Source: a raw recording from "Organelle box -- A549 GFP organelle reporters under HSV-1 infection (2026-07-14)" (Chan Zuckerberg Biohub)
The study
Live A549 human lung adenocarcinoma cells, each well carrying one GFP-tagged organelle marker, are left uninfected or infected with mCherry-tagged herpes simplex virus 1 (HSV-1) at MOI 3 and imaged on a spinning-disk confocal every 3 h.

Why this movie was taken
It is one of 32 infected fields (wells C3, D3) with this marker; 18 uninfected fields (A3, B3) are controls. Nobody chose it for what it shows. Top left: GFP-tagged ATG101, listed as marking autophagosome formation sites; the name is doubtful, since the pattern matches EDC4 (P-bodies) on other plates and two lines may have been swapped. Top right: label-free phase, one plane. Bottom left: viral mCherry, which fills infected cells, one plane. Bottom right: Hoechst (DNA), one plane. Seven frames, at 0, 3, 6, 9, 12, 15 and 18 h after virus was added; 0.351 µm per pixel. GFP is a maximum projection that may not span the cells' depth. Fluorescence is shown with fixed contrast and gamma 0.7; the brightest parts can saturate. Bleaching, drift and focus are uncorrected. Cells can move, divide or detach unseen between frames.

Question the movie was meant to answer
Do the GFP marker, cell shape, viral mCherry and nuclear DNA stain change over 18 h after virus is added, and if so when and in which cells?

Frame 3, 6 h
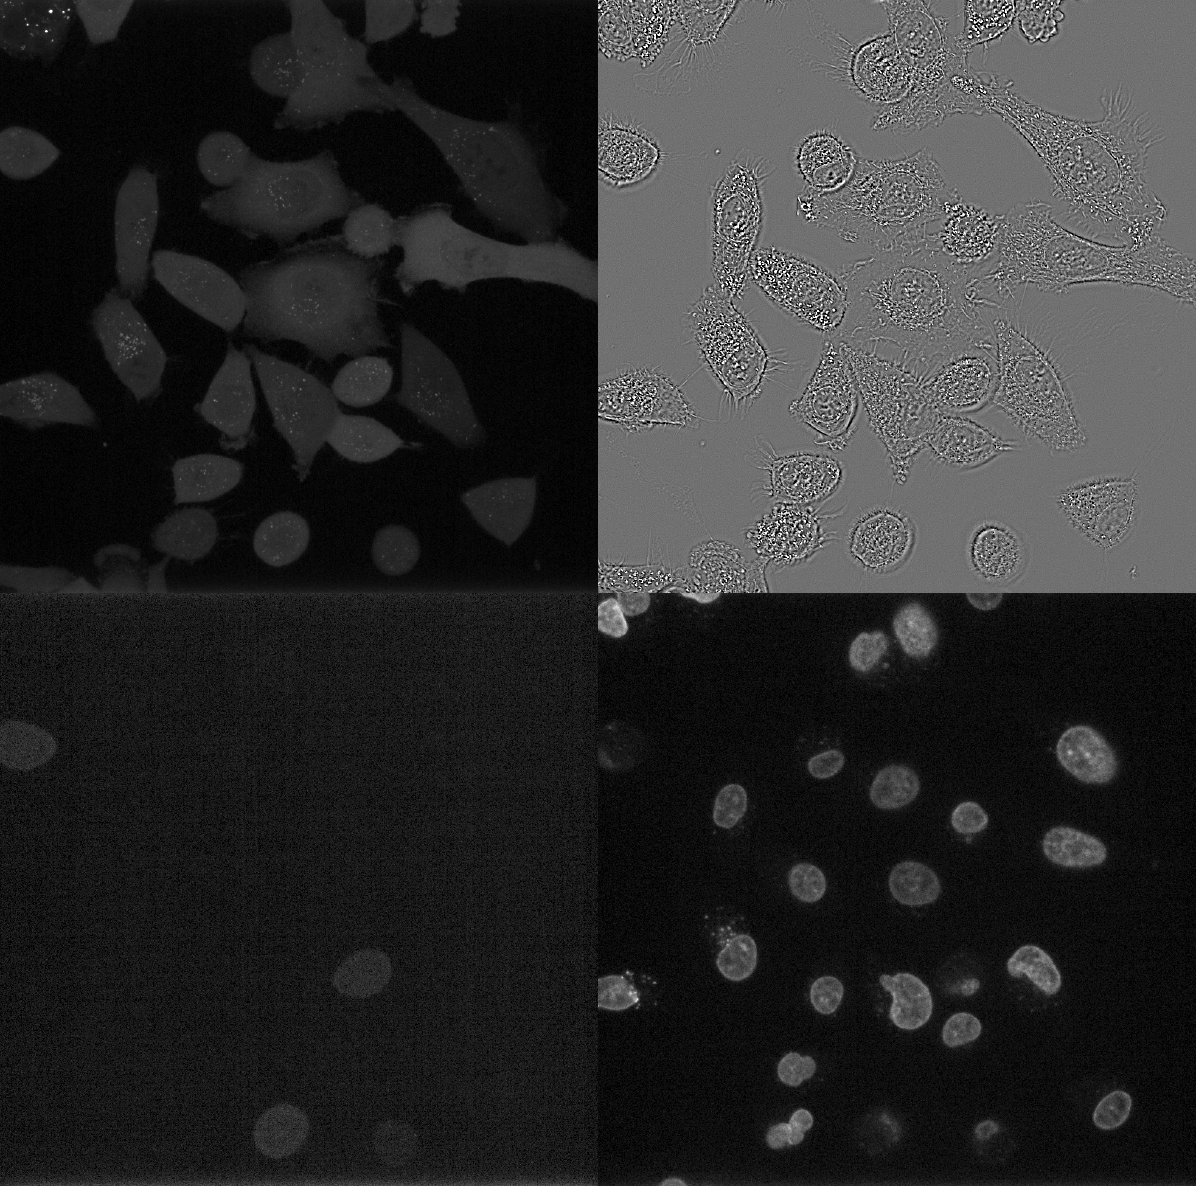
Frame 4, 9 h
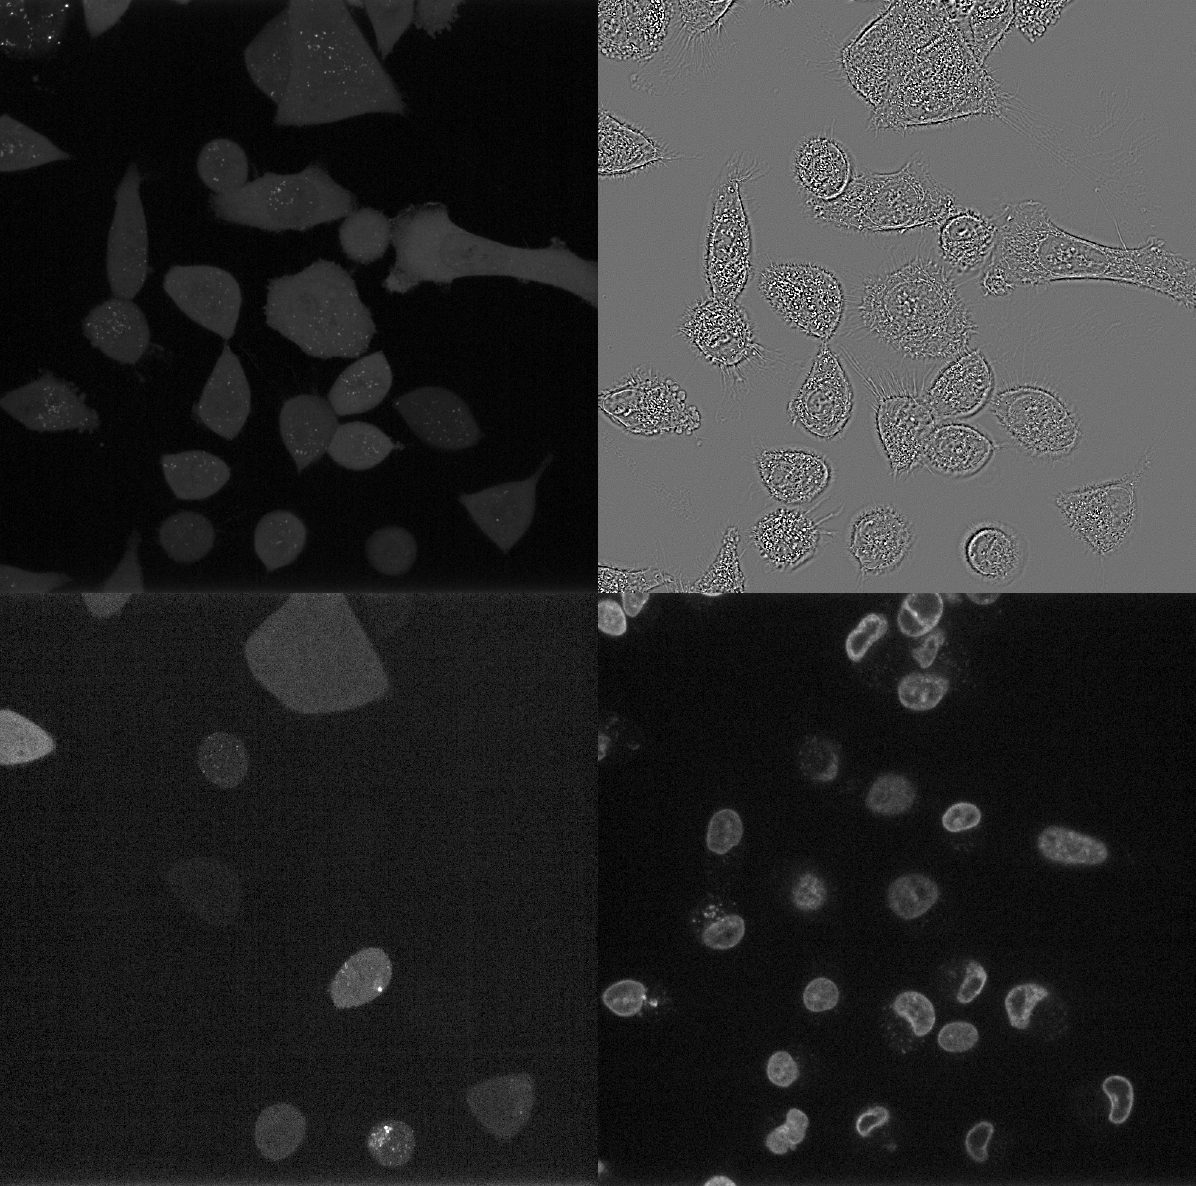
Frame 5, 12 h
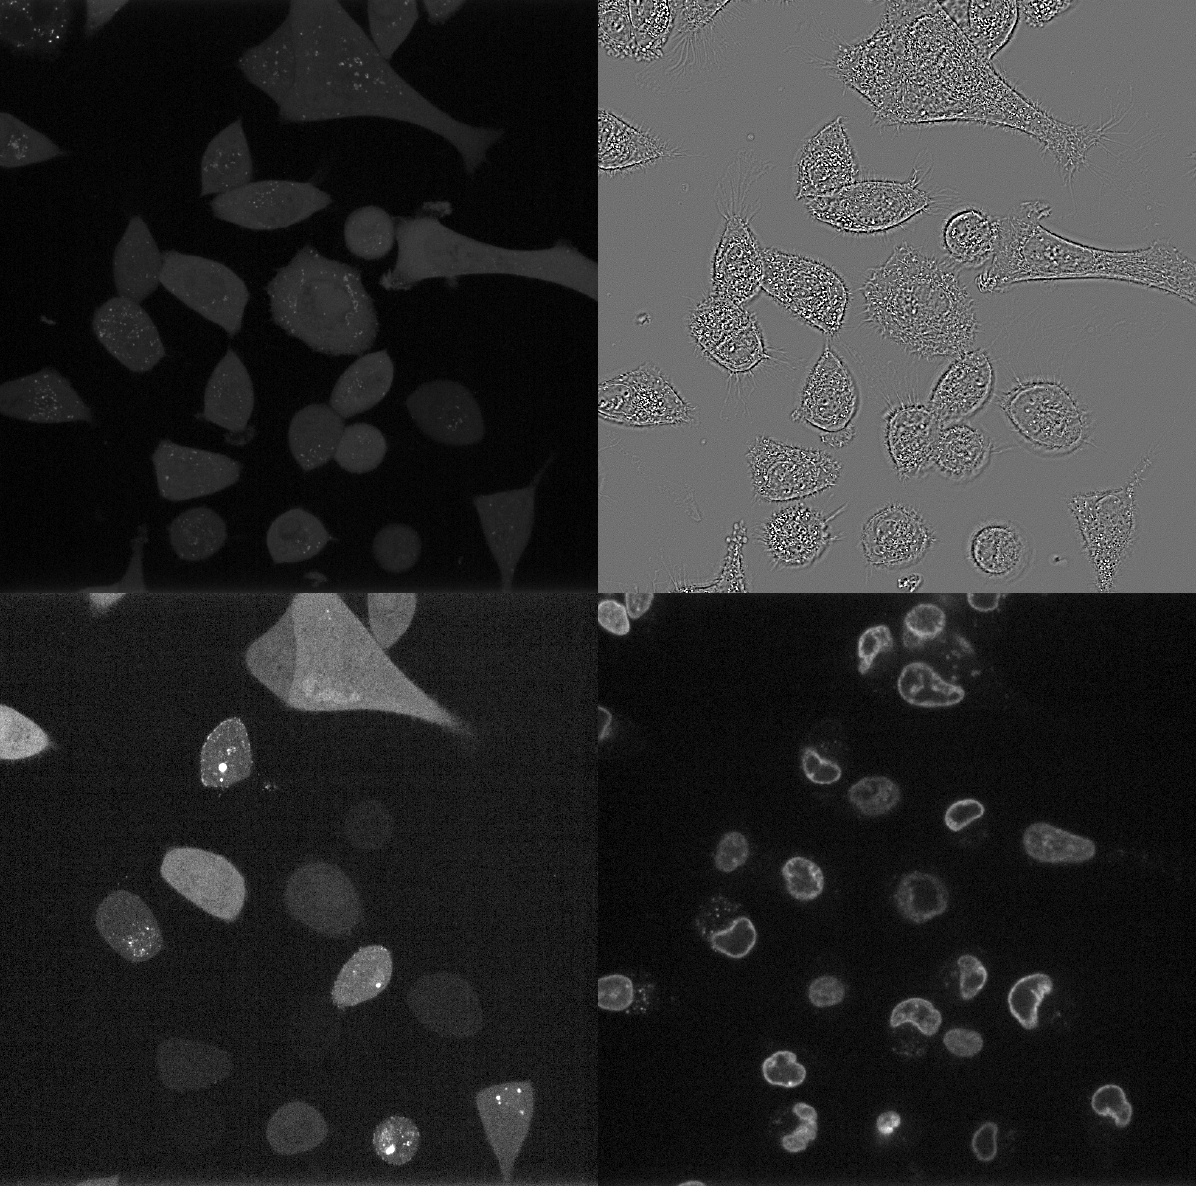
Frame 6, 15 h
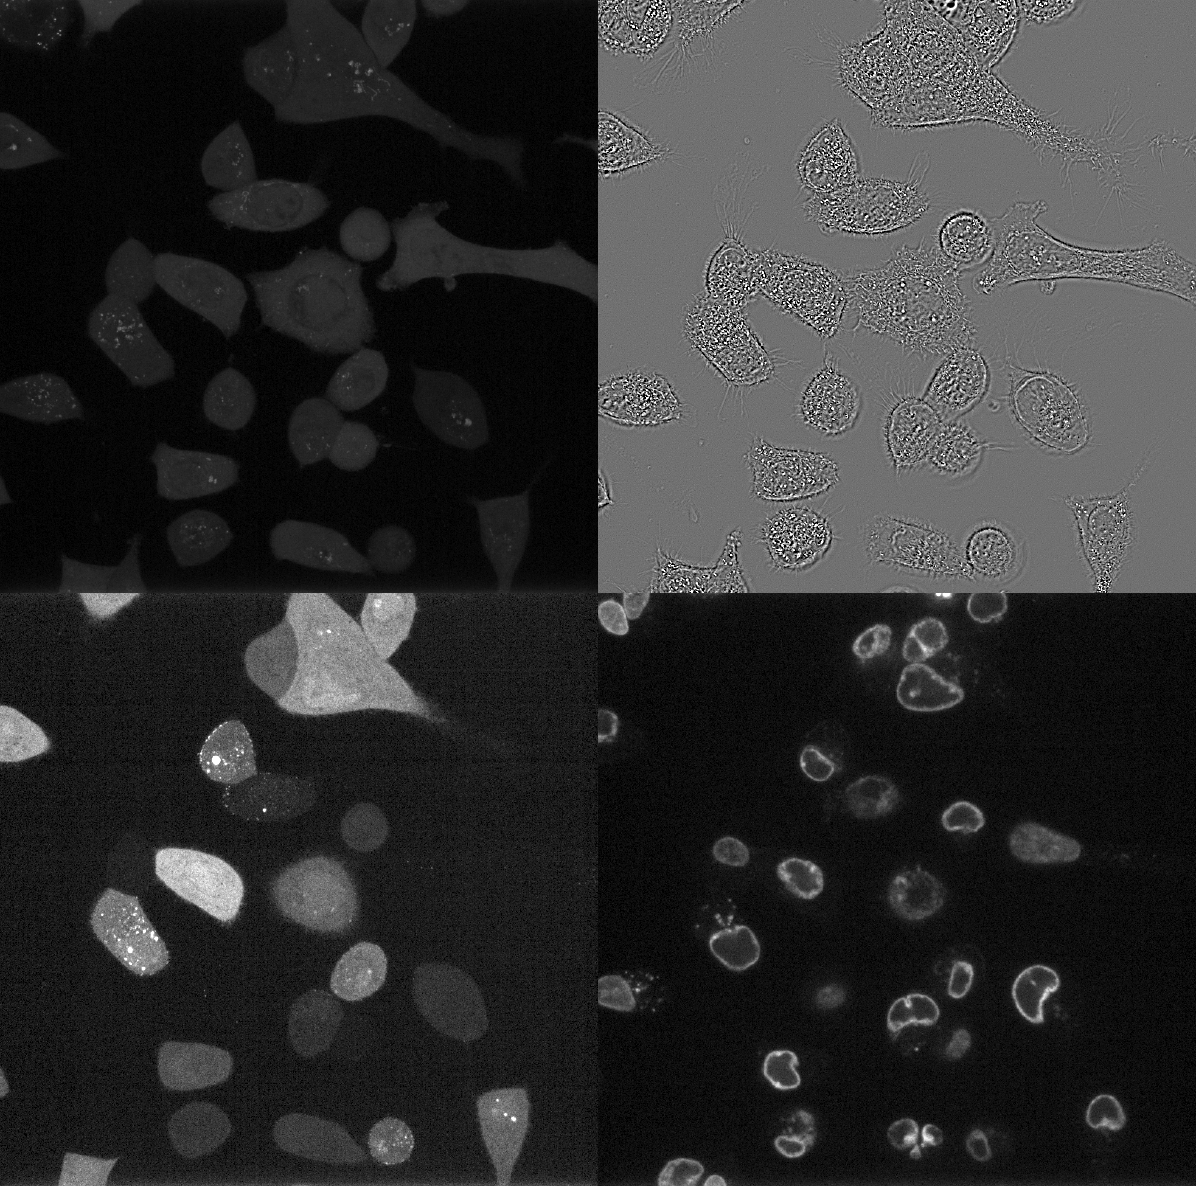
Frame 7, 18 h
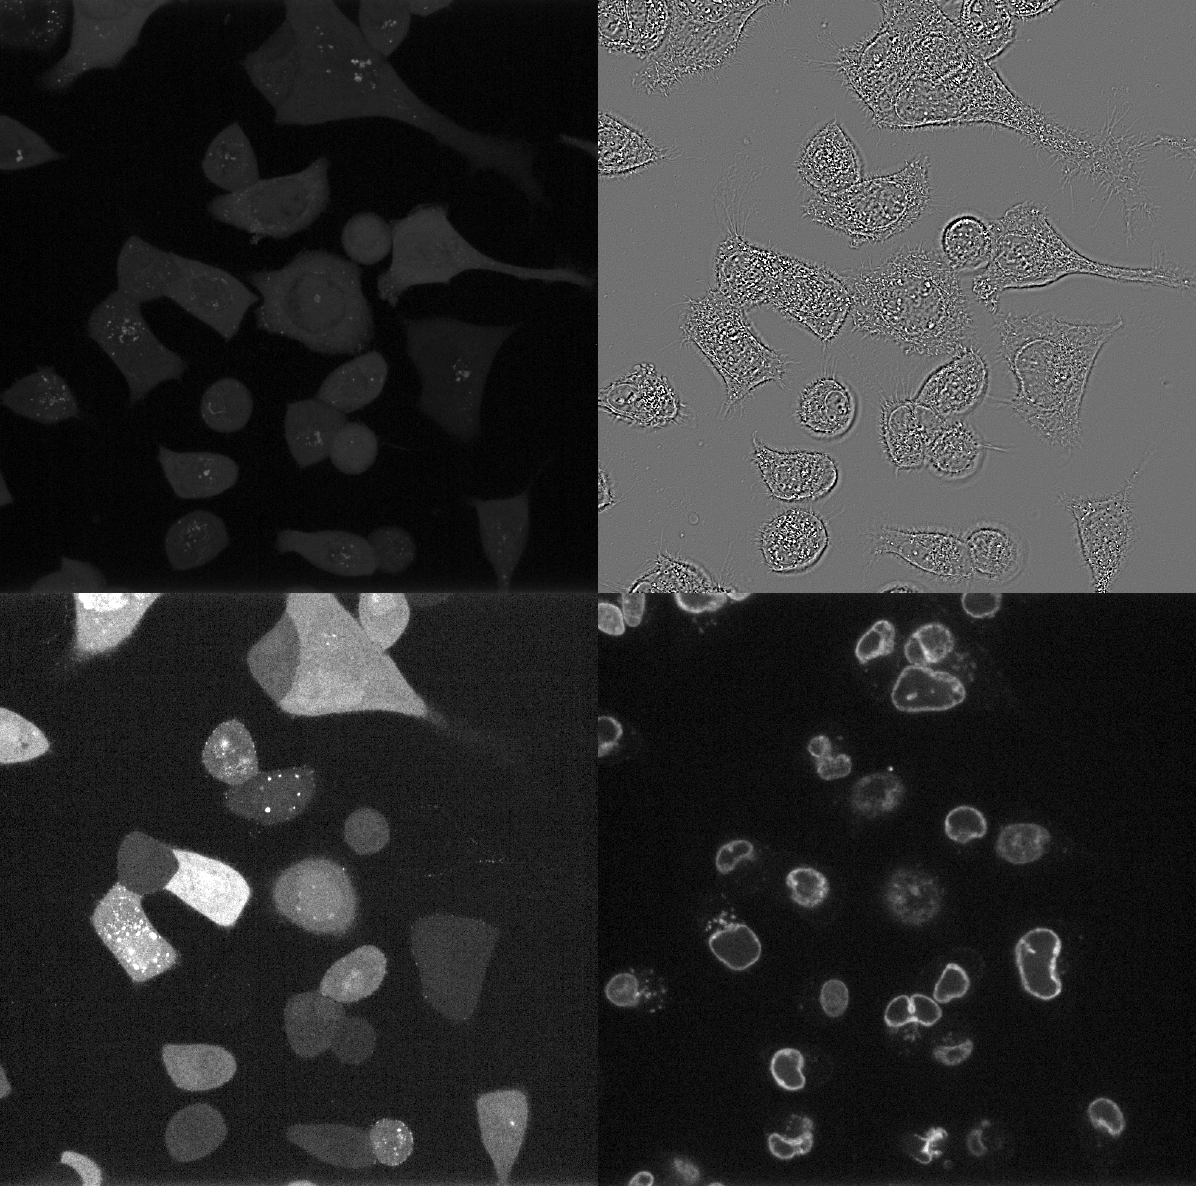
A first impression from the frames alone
MCherry particles mark a cell while its diffuse viral reporter is still very low. At 12 h a few mCherry specks lie just outside the upper spotted cell. At 15 h a neighbour touching it carries discrete bright spots, several along its margin, while its diffuse mCherry is barely above background. At 18 h the spots are still bright and the diffuse signal is only slightly higher. Brightness of spots therefore does not scale with the cell's own soluble reporter. If the spots were aggregates of the cell's own mCherry, they would be expected to follow diffuse expression. Transfer from the infected neighbour (virions, light particles, vesicles or engulfed debris) is an inferred alternative and would show cell-to-cell spread directly. Aggregation of a tagged viral structural protein made in this cell is the main competing reading, and the nature of the mCherry fusion is not given.

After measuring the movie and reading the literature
Viral specks precede viral glow in one cell
In one cell touching a heavily speckled infected neighbour, bright viral specks were seen before the cell made detectable viral red protein, which fits but does not prove virus passing between cells, while the larger spots six hours later look like the cell's own product in its nucleus.

The tests that would show transfer (fast z-stack imaging, a labelled recipient, a block on new expression) cannot be run here, so transfer is inferred from one cell.

What is seen: a cell touching a heavily speckled HSV-1-infected neighbour carries viral mCherry specks at 12 h, the strongest 38 noise SD, while its nucleus and cytoplasm show no detectable diffuse mCherry (-2.3±0.9 and -1.4±0.6). Nothing was there through 9 h. By 15 h the cell is mCherry-positive.

Three details in the first account need correcting. The 12 h specks are over the recipient's nucleus, not the ground. The diffuse signal more than doubles between 15 and 18 h (nucleus 52 to 125, cytoplasm 27 to 60). And the spots change: a cluster over the upper nucleus at 12 h, small left-margin spots and one large spot at 15 h, and six strong spots in or at the edge of the nucleus at 18 h, only one of which may persist from 15 h.

I then asked how unusual the 12 h state is. A speck of 20 SD or more over the nucleus occurs in 1 of 293 infected nucleus-frames with diffuse below 8 (this cell), 0 of 134 at 8-25, and 15 of 86 at 25-140; 0 of 498 uninfected. Strong nuclear spots thus normally accompany measurable diffuse signal. This cuts both ways. It makes the 18 h spots ordinary: viral protein the cell made, possibly a tagged capsid protein, though the record does not name the tag. It makes the 12 h specks an outlier, better explained by material from outside. Against that, a D_3_6 cell acquired spots at diffuse of only 27 within one interval, so early foci of the cell's own remain possible; there is one clear case, none in three other infected fields, and the specks are not at the contact.

Whether the specks started the infection is untested. Twelve of 45 speck-free negative cells from 9 h on also switched on by the next frame, and one speck-bearing cell far from a bright cell did not. An apparent excess of spotted dim cells beside bright cells was set aside because of segmentation error.

The data form limits this. mCherry is one plane, so projection did not create the overlap, but specks and nucleus could differ in depth within the section; gamma and saturation compress the brightest spots; 3 h sampling hides any passage.

The biology is known. HSV-1 with mRFP-VP26 was filmed passing particles to an uninfected Vero neighbour whose nucleus turned red about 4 h later (PMC10883806), and GFP-VP26 particles reach neighbouring nuclei (PMC3432071). What is left is one probable instance in A549.

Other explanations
1. 12 h specks are the cell's own first nuclear foci: about 0.25. For: they project onto its nucleus; a D_3_6 cell goes from no spots and 2.4 diffuse to five spots of up to 26 SD at only 27 diffuse within one interval, so foci can lead a weak pool. Against: 38 SD at no detectable diffuse is the only such case in 427 nucleus-frames below 25; nothing as strong is at that place at 15 h.
2. A donor process lying over the recipient: about 0.1. GFP shows none, but one mCherry plane cannot exclude it.
3. Particles from the medium or inoculum: about 0.08. For: faint specks occur on other negative cells, including one at 0 h in C_3_12 and one in D_3_6 (9-10 SD). Against: those are much weaker.
4. Noise, hot pixel or GFP bleed-through: about 0.02. Multi-pixel; 0 of 498 uninfected nucleus-frames; not matched to GFP puncta.
Virus particles and engulfed debris cannot be separated within the leading reading.

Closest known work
PMC10883806 (opened), the nearest: text and Fig 10B legend describe HSV-1 mRFP-VP26/gM-pHluorin in Vero cells; a bolus of particles passes from an infected to an uninfected neighbour at about 14 hpi and mRFP-VP26 appears in the recipient nucleus about 4 h later. Same: specks first, nuclear signal hours later, contacting cell. Different: transfer was seen at 60 s steps with a known tag; here transfer is inferred. Left as new: only one probable instance in A549.
PMC3432071 (opened): GFP-VP26 particles spread to neighbouring cells and reached the neighbouring nucleus (Fig 3Ei); nuclear aggregates depend on the tag. Different: fixed cells.
PMC6570482 (opened): ICP4-YFP imaging with late peaks of new infection read as probably secondary infection. No particles.
PMC12716837 (opened): infected cells progress at different rates; capsid-tag puncta in nucleus and cytoplasm. No transfer.
PMC11915863 (abstract opening only): HSV-1 spread in skin.

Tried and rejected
Automatic nucleus mask at 12 h gave 26.6 with 1711 masked spot pixels, probably because it merged with the donor's nucleus (inference; not drawn); replaced by a fixed ellipse and an independent segmentation.
Detector using a 19-pixel median missed the 12 h cluster, where the local median was 47, so the a check dim-cell counts are a lower limit; the versions in checks find the case.
Contact test: spotted low cell-frames had a bright cell within 70 px in 47% against 15% of unspotted (19 and 97). Not used as evidence: in at least the D_3_3 example the 'spots' look like the bright neighbour's edge given to the wrong cell, and frames are not independent.
Outcome test: 2 of 2 speck-bearing negative cells near a bright cell switched on at the next frame, against 2 of 5 near and 10 of 40 far without specks; the one far speck-bearing cell did not (0 of 1). Too few, and both positives are from the main movie.
The last dim C_3_12 and D_3_3 cells with specks are faint and at the last frame, so no outcome.
Not run: all 32 infected fields, z-stacks, faster imaging, blocked expression, labelled recipients; not available here.

